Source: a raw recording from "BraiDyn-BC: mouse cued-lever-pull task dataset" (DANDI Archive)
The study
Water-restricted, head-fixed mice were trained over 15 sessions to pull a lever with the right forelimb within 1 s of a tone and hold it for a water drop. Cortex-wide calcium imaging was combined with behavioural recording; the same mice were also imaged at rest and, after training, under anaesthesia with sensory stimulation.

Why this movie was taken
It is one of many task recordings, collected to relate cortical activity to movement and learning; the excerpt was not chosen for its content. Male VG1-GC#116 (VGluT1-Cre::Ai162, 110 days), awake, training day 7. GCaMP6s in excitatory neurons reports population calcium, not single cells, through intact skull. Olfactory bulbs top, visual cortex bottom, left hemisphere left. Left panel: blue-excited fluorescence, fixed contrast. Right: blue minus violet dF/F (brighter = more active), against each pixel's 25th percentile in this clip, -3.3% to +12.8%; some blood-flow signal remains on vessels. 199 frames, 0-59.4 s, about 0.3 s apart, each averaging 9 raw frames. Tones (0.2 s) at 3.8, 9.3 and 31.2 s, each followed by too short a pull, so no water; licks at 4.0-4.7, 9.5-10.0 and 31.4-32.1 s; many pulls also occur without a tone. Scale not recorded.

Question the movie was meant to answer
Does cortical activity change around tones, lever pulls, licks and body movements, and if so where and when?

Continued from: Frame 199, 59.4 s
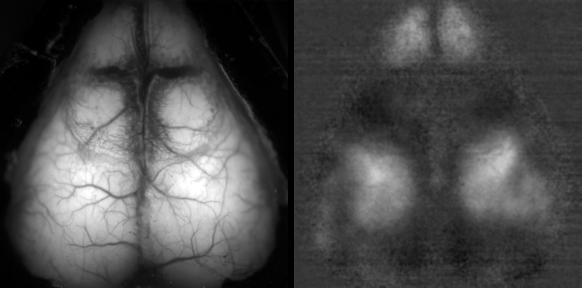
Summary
Excitatory neurons of dorsal cortex form a coupled bilateral network that moved among a few patterns, and lever pulling explains much of the cycle. In the body-engaged pattern, limb-trunk somatosensory cortex is active on both sides, usually with the bulbs. Of its 14 main peaks, 13 fell during or within 0.4 s of a recorded pull bout, and its level followed body movement on the load sensor (correlation about 0.8), so movement and its sensory feedback probably drive it; widespread movement-related cortical activity is known from other tasks (PMC8324299). In the posterior pattern, visual and probably retrosplenial cortex are active while limb areas are low (14.4, 23.1, 37.8, 42.0 s). Widespread lows (22.2, 28.8 s) and sparse paired foci (47.7 s) fall between pulls. Around the tones, frontal cortex joined somatosensory cortex on both sides, fading around or soon after the last lick, before limb cortex. Many waves retreated front to back, though not at 40.5 s. Shared thalamic, callosal and arousal drive probably gives the symmetry. The bulbs often rose with limb cortex, but barely during the third tone wave. GCaMP6s blurs timing, and blood or motion signal exaggerates some swings.

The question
Yes for movement, partly for the rest. Limb-trunk cortex rose with nearly every pull bout, cued or not, typically within about 1 s of its start (only weakly at 23.8 s). Frontal cortex reached 6-9% in the three tone-pull-lick episodes (4.2-4.8, 9.6-10.2, 31.5-32.4 s) but at most about 3% in the 13 uncued pull bouts, none with licks. Two other sessions of this mouse (days 12 and 14) show the same tendency, though a few uncued pulls there engaged frontal cortex moderately. Tone, pull and licking overlap too closely to separate here. In another mouse, pulls with licks but no tone raised frontal and limb cortex strongly, while missed tones without a pull soon after gave little limb response, so movement and licking rather than sound probably drive most of the rise. Limb activity was already rising before the first tone (from 2.4 s, without a pull) and began leaving its low just before the second; the third starts most cleanly. Three unrewarded trials cannot show learning.

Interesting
1. Probable barrel cortex was often active before pulls while limb-trunk cortex was still low (20.1, 46.2, 52.2, 57.9 s), and limb cortex followed once pulling began. In the second before pulls, barrel exceeded limb signal more than at shifted times, here and in two later sessions of this mouse. Whisking or postural preparation may precede the forelimb. Confidence: moderate for the sequence, low for its cause. Test by aligning whisker and body video to calcium, and by silencing whisker motor cortex.

2. Bulb activity tracked pulls and body movement but separated from cortex at 29.1-32.4 and 47.7 s. In other work bulb output neurons lock to sniffing without odour (PMC7378796), so sniffing and arousal may drive bulbs and cortex through partly independent routes, and licking may interrupt sniffing. Confidence: moderate for partial coupling, low for mechanism, because abrupt bulb drops suggest blood or motion signal. Test with respiration and pupil recording, odour control and a calcium-insensitive fluorophore.

3. Sharp bilateral visual surges at 14.4, 23.1 and 42.0 s came 0.1-0.7 s before uncued pulls. They may mark arousal, eye or postural movement before the pull, sharpened by slight brain motion. Confidence: moderate for timing, because only three such surges occurred and many pulls lacked one; low for cause. Test with eye video, darkness and many more pulls.

